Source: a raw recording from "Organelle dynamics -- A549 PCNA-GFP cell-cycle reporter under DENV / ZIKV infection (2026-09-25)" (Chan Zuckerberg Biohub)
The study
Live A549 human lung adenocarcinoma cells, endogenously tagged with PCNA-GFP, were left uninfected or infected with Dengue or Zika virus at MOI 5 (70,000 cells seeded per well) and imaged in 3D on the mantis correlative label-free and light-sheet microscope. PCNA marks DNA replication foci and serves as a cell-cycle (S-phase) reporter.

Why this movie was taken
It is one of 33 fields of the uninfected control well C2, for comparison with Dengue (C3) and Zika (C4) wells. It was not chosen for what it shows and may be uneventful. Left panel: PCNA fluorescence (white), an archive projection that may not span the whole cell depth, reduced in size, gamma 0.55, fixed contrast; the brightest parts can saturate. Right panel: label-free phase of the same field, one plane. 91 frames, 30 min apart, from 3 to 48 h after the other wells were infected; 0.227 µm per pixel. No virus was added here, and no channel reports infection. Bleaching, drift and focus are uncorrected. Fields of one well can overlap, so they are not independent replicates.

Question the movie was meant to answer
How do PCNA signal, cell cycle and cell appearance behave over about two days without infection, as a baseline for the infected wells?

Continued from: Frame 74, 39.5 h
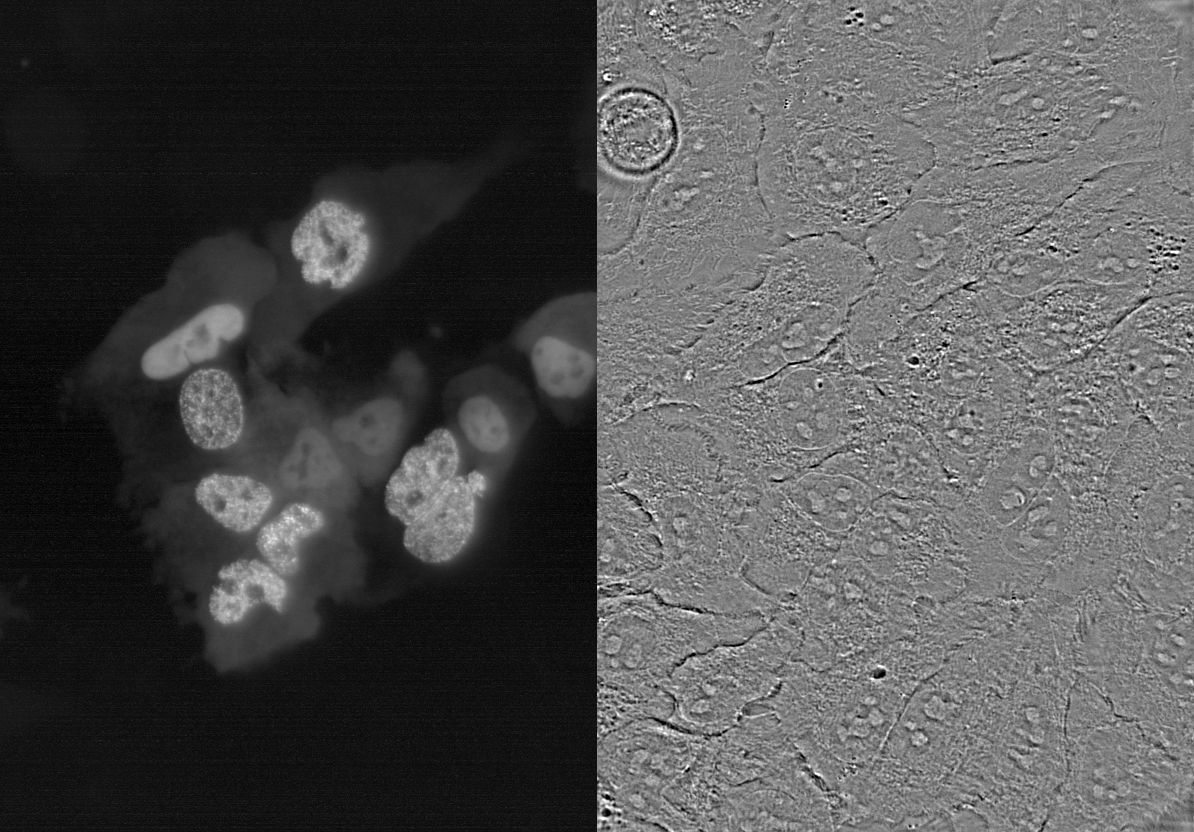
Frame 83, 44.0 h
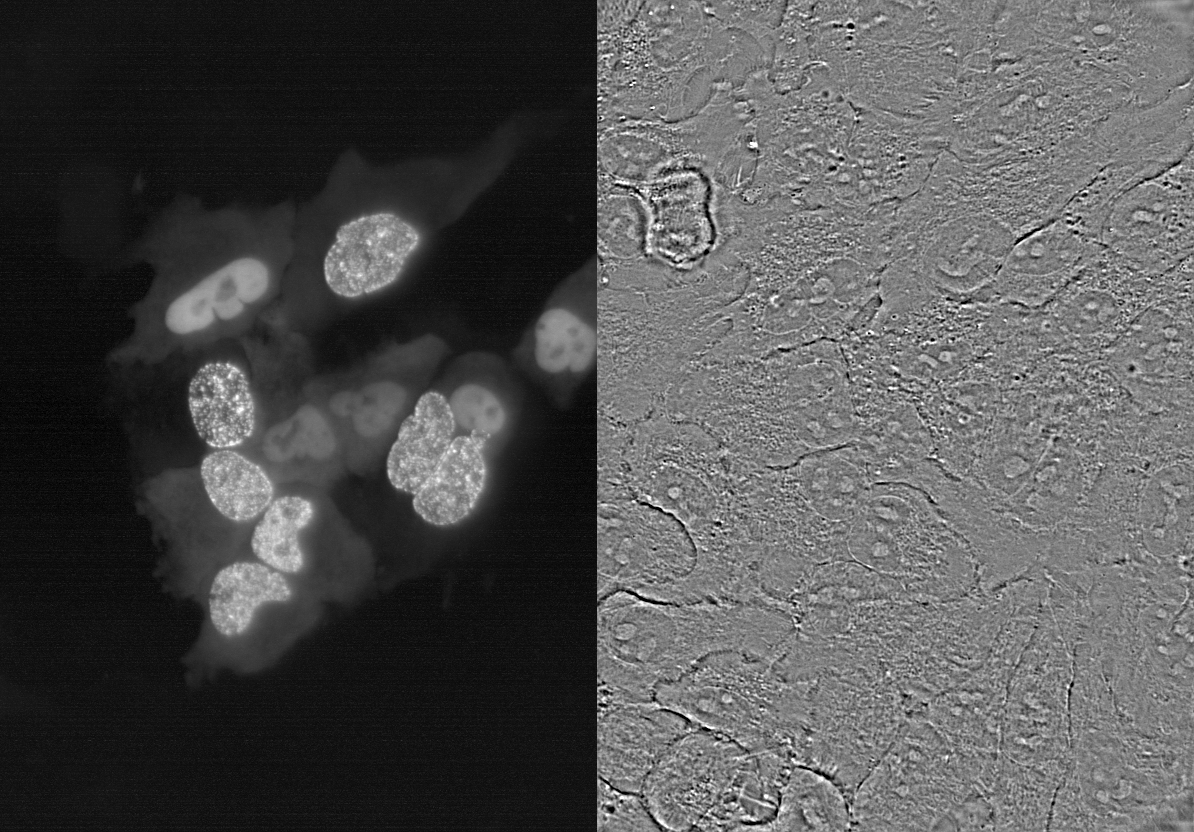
The second-generation nuclei move through S phase without a bright cell dividing. The rounded nucleus in the left cluster leads: its fine PCNA speckle gains a peripheral rim by 42.0–42.5 h and gathers into bright, separate foci on darker nucleoplasm by 44.0 h, about 12 h into S, suggesting late-domain replication. The budded nucleus and its sister gain sharper, peripheral foci, consistent with mid S. The attached small body keeps pace: PCNA leaves its interior from about 41.5 h and lines its edge as a rim with small spots, so its DNA seems to shift to peripheral domains as the large nuclei do.

The elongated cell's upper-right daughter reaches a sharp, rimmed pattern after only 6.5 h of S, while its sister remains diffuse about 14 h after division. The central pair's four daughters are also still diffuse.

Weakly labelled cells continue to divide in the crowded layer: the round upper-left cell blebs at 40.0 h and is two flattening cells with a border between them by 41.0 h, so it divided; another becomes two blebbing bodies by 43.0 h, and a third is waisted at 44.0 h, probably furrowing.

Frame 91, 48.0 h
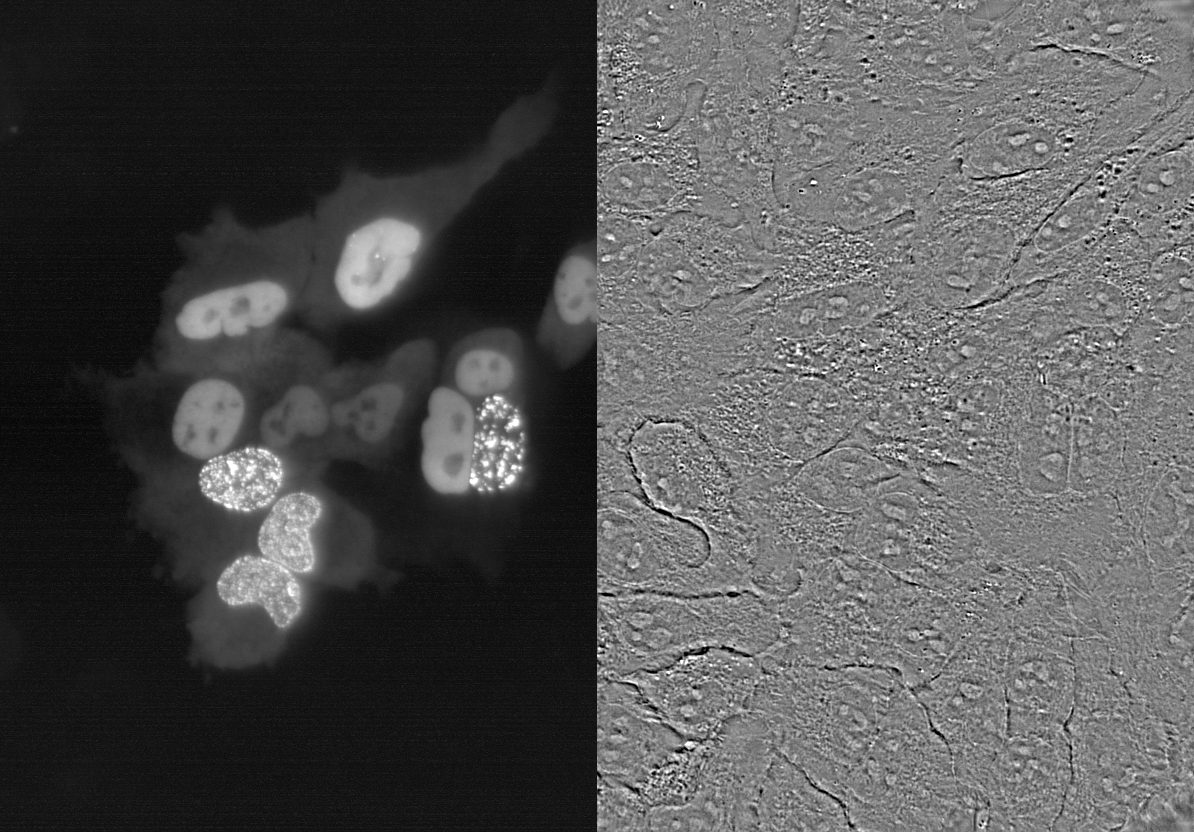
Replication ends in three second-generation nuclei, and no bright cell divides. In each, PCNA gathers into large late-S clusters and is then mostly released. The left cluster's rounded nucleus is clustered at 45.5 h, keeps a few spots at 46.0 h and is even by 46.5 h, after about 14 h of S. Of the right-hand pair, the sister that started half an hour later is even by 47.5 h, while the budded nucleus stays clustered beyond 15 h. The small body's rim breaks into late spots by 46.5–47.0 h, and only traces remain at 47.5 h, so it finishes slightly before its parent nucleus. The elongated cell's upper-right daughter releases PCNA by 48.0 h after only 10.5 h. The left cluster's second nucleus enters late S; the two below it remain finer-grained.

The fast daughter's sister is still diffuse 18 h after division, yet its nuclear PCNA has roughly doubled since 30.5 h, which suggests a slow G1 more than withdrawal from the cycle. The central pair's four daughters are diffuse after about 13 h, the left-hand two still dim. Crowding may slow S entry, yet weakly labelled cells still divide: the waisted one flattens by 45.5 h, another shows a metaphase-like plate at 45.0 h and is pinched in two by 45.5 h, and one rounds at 46.0 h, blebs and flattens.

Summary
PCNA clamps polymerases to replicating DNA, so it is diffuse in G1 and G2, focal in S and cell-wide in mitosis. These uninfected cells started subconfluent and unsynchronised. Two replicating neighbours finished S by about 8–9 h and divided near 10–10.5 h. A first wave of S entry followed at 10–16 h, with one later starter near 21 h. Replication opened with coarse foci, became finely speckled, moved to the nuclear edge, then formed large late clusters whose PCNA was mostly released within about half an hour. The cells that stayed in view divided between 25 and 35.5 h, and several of their daughters entered S from 32 h. By 48 h three second-generation nuclei had finished replicating, while other daughters remained diffuse. Two bright cells followed from birth had cycles of about 22 and 25 h; two weakly labelled granular sisters took about 23 and 31 h. Other cells with little or no detectable PCNA also divided. The gap between two cell sheets, about a quarter of the field at first, was nearly closed by 30 h and gone by 33 h.

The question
The movie answers partly. Bright cells give a clear baseline: S lasted about 10.5–16.5 h and G2 about 1–5 h, while G1 ranged from about 4.5 h to beyond 18 h. S is longer than the 7.2 h reported for HeLa by live PCNA imaging, where G2 took about 2 h (PMC3447815). Foci at 13.5 and 23.5 h, and diffuse beside focal nuclei at 32.5 and 48 h, show this mixture. In phase, cells rounded, blebbed and respread at division and closed the gap; no death was confirmed, and the one long-blebbing group, after rounding at 22.5 h, had flattened by 31.5 h. Blebbing, even for hours, therefore should not count alone as a virus effect. The limits are one field, few bright cells and many cells too weakly tagged to stage. Without the infected wells, no viral effect can be judged.

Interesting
1. Misshapen nuclei kept cycling. The lobed nucleus replicated in both lobes (13.5, 23.5 h) and divided near 28 h. Another nucleus budded a small body in G1 by 29.0 h, which gained foci with it at 32.5 h, then a rim and late spots, fading near 47.5 h. Budding in interphase, with a thin stalk, is known in other cells (PMC3206950). I am confident that the body budded after mitosis and loaded PCNA on its parent's schedule; whether it stayed connected is less sure. Lamin, DNA and EdU imaging in 3D would test this.

2. S phase opened with coarse foci that became finer within hours. In the elongated cell, PCNA granularity rose about threefold by 13.5 h, fell by a third by 16.5 h, then peaked at 25.5 h. In HeLa, early foci instead grew steadily in number and volume (PMC3447815). The pattern recurred; its cause is a guess, perhaps PCNA spreading from few early domains to many. Pulsed EdU with super-resolution imaging could test it, alongside untagged cells.

3. Sister timing diverged: one of the elongated cell's daughters finished S by 48 h while the other was still diffuse 18 h after division. Its nuclear PCNA kept rising, whereas PCNA falls when some cell types leave the cycle, though not in HeLa (PMC5464964). Damage-induced p21 can delay G1, but sisters' p21 levels usually match (PMC5364389), so inheritance alone may not explain the split; crowding could add to it. The divergence is clear, the cause unknown. A p21 or CDK2 reporter at several seeding densities would separate these.

